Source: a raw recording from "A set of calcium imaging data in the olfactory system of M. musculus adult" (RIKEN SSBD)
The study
In vivo two-photon calcium imaging (Olympus FV1000) at several levels of the adult mouse olfactory system, comparing activity during nasal airflow with activity during odors at several dilutions. Most recordings are narrow strips scanned at about 28 Hz to follow single sniff cycles.

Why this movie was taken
It is one trial of a concentration series in a tracheotomized living mouse; the trials listed are benzaldehyde 1:900, 1:300 and 1:100, valeraldehyde 1:900 and a no-odor blank. This trial is labelled benzaldehyde 1:900 (from the file label). GCaMP3, brighter when calcium rises, reports mitral/tufted cells, inferred to be dendrites in glomeruli; no structure is labelled. Artificial sniffing, inferred one cycle per 0.6 s. Both panels show the same 437 x 24 µm strip (0.66 µm per pixel, enlarged 3x). Top: gray fluorescence. Bottom: dF/F against the 48-53 s mean, 4 µm blur: black no change, red +30%, yellow +80%, white +150% or more, blue -25%, cyan -50%. 207 frames, 0.106 s apart, each the mean of 3 scans, 48.0 to 69.9 s of a 73 s recording. Stimulus times are not recorded; odor onset near 55 s is only inferred from sampled trials of this series, offset unknown. No motion or bleaching correction; detector offset not subtracted.

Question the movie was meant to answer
Does fluorescence along the strip change during this odor trial, and if so where, when, in which direction, and with any sniff-cycle rhythm?

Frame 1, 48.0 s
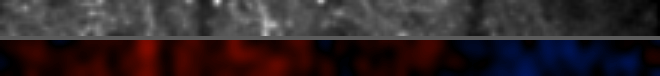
The strip probably crosses several glomeruli of the olfactory bulb, where mitral and tufted cells spread their apical dendritic tufts. At 437 µm it could span a handful, since mouse glomeruli have a median effective diameter near 78 µm [PMC12686850]. In each one, axons of sensory neurons sharing one odorant receptor release glutamate onto the tufts, while periglomerular and short-axon cells provide inhibition. Depolarization and spikes admit calcium, which brightens GCaMP3. Because the mouse breathes through a tracheal tube, the experimenters control its nasal airflow. Sensory neurons are known to respond to airflow pressure as well as odorants, so clean air alone can pace the bulb. The trial asks how dilute benzaldehyde alters that activity.

At this moment, inside the baseline period and before the inferred odor onset, the tissue is already uneven. GCaMP3 fills a mottled, fibrous neuropil interrupted by narrow dark gaps, perhaps glomerular borders or blood vessels. Much of the brighter neuropil sits about 3-7% above its own baseline mean, up to about 15% in patches, while the dim end lies a few percent below. Neighbouring dendritic territories may therefore be in different phases of the sniff cycle, but one frame cannot separate such a rhythm from spontaneous activity, slow drift or tissue movement.

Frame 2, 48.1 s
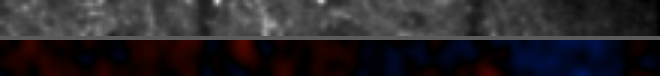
Much of the neuropil falls back toward its baseline mean within about 0.1 s, still before the inferred odor onset. The brighter dendritic territories lose about 2-5 percentage points, and some small areas now lie slightly below the mean. The dim end stays 2-3% low, so it shows no clear opposite swing yet that would support the idea of territories in different sniff phases.

A shared decline could be the falling side of an airflow-driven calcium transient, as glutamate release wanes and the tufts clear calcium. GCaMP3 decay times of about 0.22-0.25 s have been measured in beating heart cells [PMC4630588], and the baseline mean already contains calcium signal, so a loss of a few percent this quickly is within the indicator's reach. The fibres do not shift sideways by a measurable amount, although a very small focal movement cannot be excluded. A repeat about 0.6 s later would favor a sniff-locked rhythm, although airflow-locked movement could repeat too.

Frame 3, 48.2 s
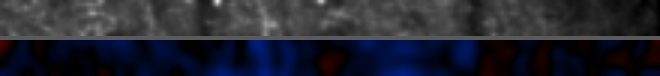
Fluorescence in the brighter dendritic territories keeps falling and is now mostly below its baseline mean, by about 5% on average and about 10% around the bright upright process. Because that mean averages over many presumed sniff cycles, a dip below it need not be active inhibition. It may be the trough between airflow-driven inputs, when sensory axons release less glutamate and the tufts pump calcium out.

The dim end does the reverse, rising from a few percent below its mean to about the mean. This raises the possibility that territories differ in sniff phase. Opposite changes at the two ends could also come from tissue tilting through the focal plane, and the dim end's low signal makes its dF/F noisier. The speed of the fall is no strong argument for movement, since a mean taken over active tufts leaves calcium to lose and the fibres stay in place. One small patch in the middle stays slightly elevated, so the fall is not uniform.

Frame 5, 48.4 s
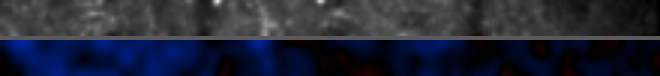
The dendritic territories reach a shared low near 48.3 s and then begin to part. The tufts on one side of the first dark gap, at the end opposite the dim one, stay 7-8% below their mean or sink slightly further. Beyond that gap, much of the central neuropil climbs back toward baseline, although the bright upright process and a few patches remain low. If the gap is a glomerular border, neighbouring glomeruli may be leaving the trough at different times, perhaps because their sensory axons respond to airflow with different delays or strengths.

The fibres look softer at 48.3 s and crisper again at 48.4 s without a sideways shift. Tufts that carry the calcium signal lose contrast against the background haze when they dim, so the softening need not mean a focal movement, though a small one remains possible. The dim end lies within 2% of its mean and breaks into weak patches, too little to tell an opposite swing from noise. With less than one presumed cycle seen, rhythm is still untested.

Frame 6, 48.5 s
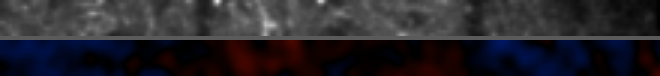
The central tufts swing from their trough to slightly above baseline within about 0.1 s, probably as the next airflow-driven input begins. The rise is clearest around the bright upright process, which was below its mean a frame ago, and its territory gains about 8 percentage points. GCaMP3 is known to rise faster than it decays, so this speed suits calcium entry. The process and nearby fibres also look crisper, as brightening dendrites would.

Recovery now reaches across the first dark gap, where the adjoining tufts return to their mean, while the far end remains about 4% low. The tufts before the gap may therefore run slightly later than the centre, the farthest ones most of all.

Beyond the second gap, the dim neuropil drops a few percent below its mean in broad patches, again opposite to the centre, as at 48.0 s. Tissue tilt or a different sniff phase could explain it. The centre's return fits a 0.6 s cycle, but one partial cycle cannot establish rhythm.

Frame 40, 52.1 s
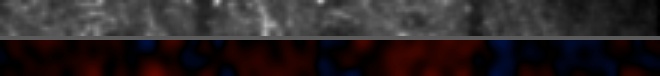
The bulb is still in its baseline state, but a sniff-locked rhythm is now established. Every territory except the far end opposite the dim one repeats clearly every 0.60 s, by about 5-7% either side of the mean in the bright neuropil. Between 48.5 and 52.1 s there is no sustained rise, although the tufts just before the first gap give stronger bursts of about 15% at 50.4 and 51.0 s, probably spontaneous variation in firing or input.

The dim neuropil swings opposite to the centre, peaking about 0.25 s before it, so this is not noise. The timing is flat across each territory and jumps within several micrometres at the second gap. Tissue tilt would grade across the strip, so separate glomeruli in different sniff phases are the better reading. Tufts beside the first gap lag the centre by about 0.05 s, and the weakly paced far end by about 0.1 s, which supports glomerular borders there too.

Airflow probably paces glutamate release onto these dendrites with different delays. The fibres move sideways by less than 0.1 µm, so lateral movement cannot produce the rhythm; a small focal component remains possible.

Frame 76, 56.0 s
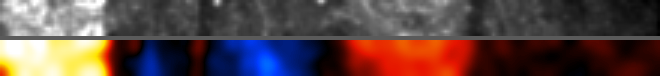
The bulb has switched from a weak sniff rhythm to glomerulus-specific responses, probably to benzaldehyde. Tufts at the end opposite the dim one jump from near baseline at 54.9 s to over 100% by 55.2 s and hold about 125-130% through the cycle, probably because their sensory axons carry a well-matched receptor. This territory stops abruptly after about 70 µm, a plausible glomerular width, before the first dark gap.

The territory around the upright process sinks from about 55.2 s to 12-14% below baseline, with the process itself near 25% below. Periglomerular or short-axon inhibition could suppress it, but imaging of glutamate in other bulbs finds that suppressed tufts nearly always receive less glutamate [PMC8059884], so weaker excitatory drive is at least as likely. Tufts before the gap dip only a few percent; a similar dip occurs at this time in the no-odor trial, so it cannot be assigned to odor. Steady opposite signs across a sharp edge argue against movement.

The next territory, about 85 µm wide, rises to about 20% at 55.2 s and peaks near 55% on average at 55.8 s, following the sniff cycle. The dim neuropil beyond the second gap joins at 55.5 s, peaks near 23% about 0.15 s earlier, and nearly returns to baseline by 56.0 s, a different sniff phase.

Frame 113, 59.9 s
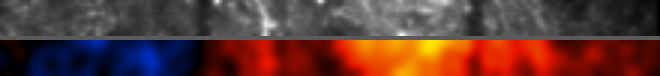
The strongly driven glomerulus has shut off while its neighbours keep responding. Its tufts fell from about 125% above baseline at 56.0 s to 40% at 58.0 s and near baseline from 59.2 s, with sniff-paced bumps on the way down. The 85 µm territory still cycles, peaking at 60-70% near 57 s and about 50% at 59.9 s, so benzaldehyde is probably still reaching the nose. Sensory adaptation or growing local inhibition therefore explains the decline better than odor offset; glutamate input to such tufts is known to adapt over successive sniffs [PMC8059884].

The dim neuropil beyond the second gap has been recruited strongly, from weak peaks near 23% to about 50% at 56.8 s and 30-40% near 59.9 s. It still peaks slightly before the 85 µm territory, by about 0.05-0.1 s, so their phase difference has shrunk but persists.

Neuropil around the upright process has moved from suppressed to about 10-16% above baseline, and near 25% at the process itself. This could be escape from inhibition or a slowly building input; the process has not shifted, so movement is an unlikely cause. Tissue before the first gap remains 5-10% low, so the response changes sign at that gap, which therefore probably marks another glomerular border.

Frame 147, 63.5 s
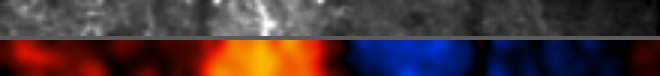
The glomeruli traded roles in a coordinated switch at about 61.2 s. The 75 µm territory around the upright process, already climbing, steps from about 20% to 55% by 61.8 s; the 85 µm territory loses its rhythm and drops below baseline by 61.5 s; and tufts beside the first gap resume sniffing. The dim neuropil gives its largest pulse, about 53% at 61.5 s, then fades by 62.8 s. Simultaneous changes in opposite directions, about 6.2 s after the response began, suggest that benzaldehyde ended here, though no stimulus record confirms it.

At 63.0-63.5 s the process territory holds about 40-55% above baseline, swinging by some 15 points with each sniff, with its low near 63.3 s. Rebound, disinhibition or an odor-offset response could sustain it. The 85 µm territory stays about 12% below baseline, from adapted sensory drive or lasting inhibition.

Before the first gap, two tuft groups cycle out of phase. Tufts beside the gap peak near 26% at 63.1 s. The formerly strongly driven glomerulus, 10-14% low at 60.1-61.2 s, has recovered and peaks near 29% at 63.3 s. Airflow probably paces it again. Their division near 70 µm matches the earlier odor-response edge, so that edge and the gap probably both mark glomerular borders.

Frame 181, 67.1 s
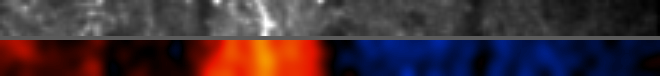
The bulb keeps the divided state seen at 63.5 s, with no new territory recruited. Tufts around the upright process still hold about 27-51% above baseline, a little less than before, and rise and fall by 15-20 points with each sniff, so airflow still paces them on top of the elevation. GCaMP3 decay alone cannot bridge several seconds, so continuing input or firing probably maintains this calcium and is slowly waning. The 85 µm territory stays roughly 10-12% low with almost no rhythm, and the neuropil beyond the second gap is now also 7-8% low. Neither falls at this time in the no-odor trial, so bleaching is an unlikely cause; prolonged inhibition or reduced sensory drive fits better.

Before the first gap, the two tuft groups still alternate across the 70 µm edge. Those beside the gap are highest at 66.6-66.7 s and reach their low near 67.0 s; the formerly odor-driven glomerulus peaks near 28% at 66.9 s. It now runs about 0.25 s behind its neighbour every cycle, compared with less than 0.1 s before the odor. The two are therefore separate glomeruli, but a fixed airflow delay cannot explain the lag; residual odor, altered sensory responses or local inhibition may have shifted it.

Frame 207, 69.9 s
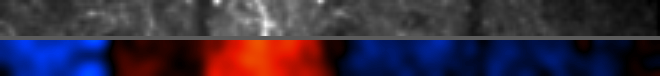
The formerly odor-driven glomerulus has lost its airflow rhythm. Its sniff peaks shrink from 25% at 67.5 s to 15% at 68.1 s and almost nothing at 68.7 s, after which its tufts sink to about 15-18% below baseline by 69.5-69.9 s. Because the baseline mean includes calcium from ongoing activity, loss of that activity alone could produce the deficit; periglomerular inhibition or weaker sensory release are possible causes. The deficit stops at the same 70 µm edge as the odor response and the tissue does not shift, which argues against movement.

Airflow has probably not stopped, since tufts across the 70 µm edge still cycle: near baseline at 69.4 s, about 20% up at 69.7 s, nearly back by 69.9 s. That peak comes about 3.0 s, or five sniffs, after the last noted one.

Tufts around the upright process remain about 30-45% elevated, peaking with these neighbours. The 85 µm territory rises to within 2% of baseline at the same time, in step with the process territory as it was before the odor, so its airflow rhythm is returning. Several seconds after the presumed odor response, each glomerulus is still following its own course, without a shared return to baseline.

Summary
Sensory axons release glutamate onto mitral/tufted dendrites in glomeruli, local interneurons can restrain those dendrites, and GCaMP3 reports the resulting calcium. From 48 to about 54.9 s the presumed glomeruli swung about 5-7% around baseline every 0.60 s, probably paced by airflow, with the dim end about 0.25 s out of step. At about 55.0 s they diverged, probably because benzaldehyde arrived. One 70 µm territory reached about 130% within 0.5 s and then faded to baseline by 59.2 s while its neighbours still responded, which suggests adaptation or inhibition. An 85 µm territory cycled up to about 70% and the dim end up to about 50%. Tufts around the upright process were suppressed by 12-15%, then climbed from about 58 s. At 61.2 s the strip switched together: the process territory stepped up to about 55%, the 85 µm territory dropped below baseline, and tufts beside the first gap resumed sniffing. The dim end gave one last large pulse. Odor offset is the likely cause. The process territory waned slowly but was still 30-45% up at 69.9 s, while the first responder regained a rhythm, lost it and ended 18% below baseline.

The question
Largely answered. Fluorescence changes along the strip in both directions, with sharp borders near 70 µm, at the first dark gap, between the process and 85 µm territories, and at the second gap. Onset at 55.0 s and the switch at 61.2 s recur in the benzaldehyde 1:300 and 1:100 trials, and fit a stimulus of about 6 s, although stimulus times are not recorded. The no-odor trial lacks the large responses. It shows a 15-20% rise in the first territory, a brief 24% pulse around the process at 55.5 s and an 8% dip in the tufts before the first gap, so small parts of the early response may come from valve or flow changes. The 0.60 s rhythm is present before, during and after odor, and persists on the late elevation. Lateral movement stays below 0.1 µm. The late deficits are absent from the no-odor trial, so bleaching does not explain them. Small focal movement is not excluded.

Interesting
1. Tufts around the process pass from suppression to elevation lasting at least 8 s. All three benzaldehyde dilutions show this, with the step near 61.2 s; valeraldehyde suppresses the same tufts, but they only return to their resting rhythm. The late elevation is thus odor-specific in these single trials, which makes generic rebound insufficient. A delayed odor response, an odor-specific offset response or disinhibition remain. Repeat trials with varied odor duration, with and without local GABA blockade, would distinguish these.

2. After odor, the first responder lags its neighbour across the 70 µm edge by about 0.25 s, compared with less than 0.1 s at rest and in the no-odor trial. The delay is therefore not fixed by airflow; residual odor, altered sensory responses or inhibition could shift it. Confidence is moderate. Recording glutamate release while shifting sniff frequency would test input timing.

3. The strongest responder regains a rhythm by 63 s, then loses it and sinks by 69.4 s while its neighbour still cycles. At 1:300 the rhythm returns only near 67.5 s, and at 1:100 the territory stays about 20% low, so recovery may be slower at higher dose. The later second loss at 1:900 is unexplained, and confidence is low to moderate with one trial each. Longer blank and odor trials with sensory-axon imaging and focus tracking would test this.

